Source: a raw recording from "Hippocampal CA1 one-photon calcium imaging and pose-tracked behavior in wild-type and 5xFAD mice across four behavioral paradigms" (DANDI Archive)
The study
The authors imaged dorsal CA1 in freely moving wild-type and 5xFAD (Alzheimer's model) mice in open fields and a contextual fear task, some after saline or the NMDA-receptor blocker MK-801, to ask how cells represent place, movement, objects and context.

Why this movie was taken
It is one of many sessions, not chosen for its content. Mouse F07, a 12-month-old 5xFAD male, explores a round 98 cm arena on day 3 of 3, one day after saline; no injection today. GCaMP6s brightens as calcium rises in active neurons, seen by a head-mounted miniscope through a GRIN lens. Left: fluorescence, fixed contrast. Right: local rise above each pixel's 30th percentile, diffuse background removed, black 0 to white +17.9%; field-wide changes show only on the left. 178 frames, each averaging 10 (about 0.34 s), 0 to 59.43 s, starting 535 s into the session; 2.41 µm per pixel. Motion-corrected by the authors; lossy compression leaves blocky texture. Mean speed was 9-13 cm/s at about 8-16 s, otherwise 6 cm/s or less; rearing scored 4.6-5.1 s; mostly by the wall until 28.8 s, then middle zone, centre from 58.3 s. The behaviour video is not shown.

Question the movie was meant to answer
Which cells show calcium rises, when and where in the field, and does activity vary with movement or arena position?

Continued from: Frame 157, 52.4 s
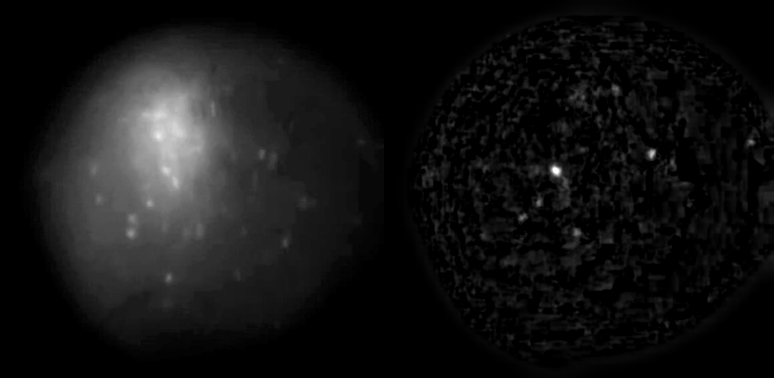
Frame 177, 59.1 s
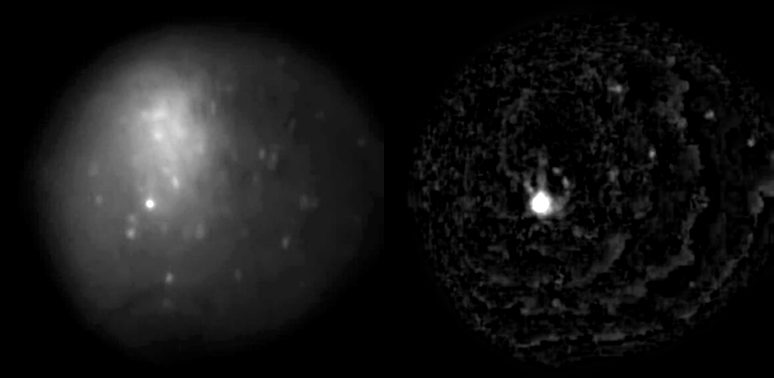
One CA1 neuron just below the dense glow escalates its firing over several seconds into one of the strongest events in this clip. Only faintly raised at 52.4 s, its soma climbs steeply from 53.1 to 54.1 s, holds roughly level until 56.4 s, then rises again from 56.8 s to about 58.1 s and is still growing slightly at 59.1 s, now standing out even in the raw fluorescence. This stepwise climb fits two rounds of repeated bursts adding calcium before earlier loads clear. The same soma, to within about a micrometre, was already raised from about 18 to 24 s, at roughly a fifth of this strength, while the mouse was by the wall, so it is not active only near the centre. Its present rise also precedes entry into the centre at 58.3 s, so arrival there didn't trigger it, though approaching could have strengthened it.

At 57.1 s, as the second climb steepens, finger-like extensions reach from the soma into the glow. They may be dendrites filling with calcium as spikes back-propagate, but active neighbours or light scattered between vessel shadows could look similar; the finger on the far side overlaps an already active source and does not brighten with the rest.

Meanwhile the 51.7 s burster winds down, and a lower central soma peaks near 55.7 s before fading. Spots and arcs toward the rim at 59.1 s accompany a background change, so recruitment there is unproven.

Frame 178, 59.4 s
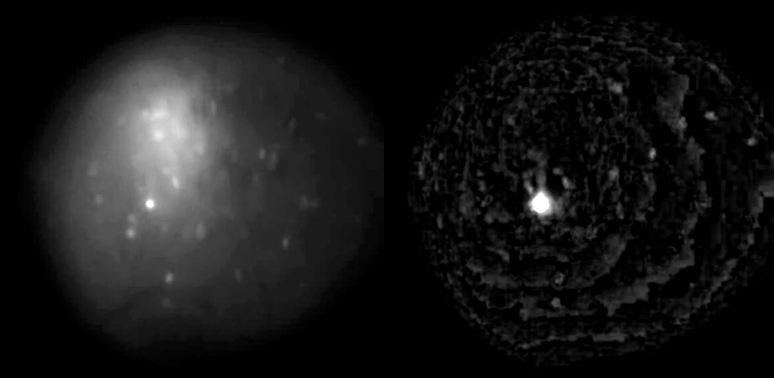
The CA1 neuron just below the dense glow holds its very high calcium as the clip ends, about a second after the mouse reaches the centre. Its soma still clips and has almost stopped growing relative to its surroundings, so spiking may be levelling off. But one 0.34 s step is short relative to GCaMP6s decay, and clipping hides the true peak, so continued firing can't be excluded. The finger-like extensions keep their places and dim only slightly, making one-frame flicker unlikely, but dendrites and weakly active neighbours still can't be told apart. The active central soma changes little. The field's diffuse fluorescence has been climbing since about 57.8 s as the mouse moves a little faster toward and into the centre; the arcs toward the rim spread as concentric bands, unlike somata, and are probably part of that field-wide change rather than recruitment.

Over this minute, two layers of activity differ. The diffuse signal and the number of active spots rose with the run, so overall CA1 activity probably varied with movement, although focus or blood changes could mimic the diffuse part. Individual neurons instead took turns while running, slow, near the wall and in the middle zone, and speed or zone alone explains little of when each one fired. Place coding remains possible, but testing it needs the mouse's path and repeated visits.

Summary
CA1 neurons, probably mostly pyramidal, fire sparsely, each driven by its own mix of place, sensory and movement-related input while interneurons restrain the rest. Spiking admits calcium and GCaMP6s brightens, then fades over seconds, so the movie shows recent bursts rather than single spikes. About a dozen cells are raised at 0 s. One cell, or a tight pair, bursts near 1 s and again near 8.7 s, and two neighbours rise around the rear at 4.7-5.4 s. During the run, further cells join at 10-12 s while the field's diffuse fluorescence peaks; most fade before the run ends, and the diffuse signal falls with it. Near the wall, an overlapping group bursts at 20-24 s as the mouse briefly picks up speed. Another burst follows re-entry into the middle zone, at 29.5-33 s. Activity is then mostly sparse, with small handovers from 36 to 52 s, one compact soma firing at 38-45 s and again at 51.7 s. Finally, one neuron just below the dense glow, already weakly active at 18-24 s, climbs from 53.1 s to a clipped peak held at 59.4 s.

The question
Partly answered. The movie shows which cells rise and when: scattered somata at 0.0 s, more mixed recruitment at 11.8 s, an overlapping group in the dense glow at 23.2 s, few cells at 35.6 s and one dominant soma at 59.4 s. Many strong events arise in or near the glow, though active cells also lie across the field. Activity does vary with movement at the level of the field: diffuse fluorescence follows speed closely (correlation about 0.8 over 2 s bins), rises about 18% around the rear, and active spots go from roughly 15 at the start to 26 in the run and under 10 late on. There was only one sustained run, however, and a later small speed-up at 42-44 s brought no such rise. Single cells follow neither speed nor zone in a simple way: several faded while the mouse still ran, and the 31.6 s burst came at about 1 cm/s. The middle zone had been visited three times before (from 4.4, 11.3 and 16.5 s) without a comparable burst of those cells, so the zone itself is a poor cue. The last neuron rose before centre entry and had been active by the wall. Without the path, repeated visits to the same spots or a matched comparison, place tuning and disease effects remain untested.

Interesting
First, the field's diffuse fluorescence tracks movement. It does so in another session of this mouse and in a wild-type mouse, more weakly in a second 5xFAD mouse, and not in a third, so it is neither universal nor evidently a disease effect. One-photon background largely reflects blurred light from out of focus [PMC7842953], so summed neuropil and deeper-cell activity is plausible, but focus or blood volume could do the same. A calcium-independent reference channel would separate these.

Second, the last neuron climbs in two steps over about five seconds, to some five times its earlier response. A strong place response, dendritic plateau potentials or single-cell hyperexcitability could explain it; one isolated cell gives little support for a network seizure. The rise is certain, its cause is not. Repeat visits to the centre, and voltage imaging in 5xFAD and wild-type mice, could separate these.

Third, neighbours in the glow repeatedly rise together, as near 5, 21 and 31.6 s. They may share input, but scatter and dense labelling could mimic this. My confidence is low to moderate. Unmixed cell traces and distance-shuffled correlations, then two-photon imaging, would test it. Separately, several lower-field somata, including a lateral pair, stay visible in raw fluorescence throughout; high resting calcium, heavy expression or autofluorescence could explain that, and histology could distinguish them.

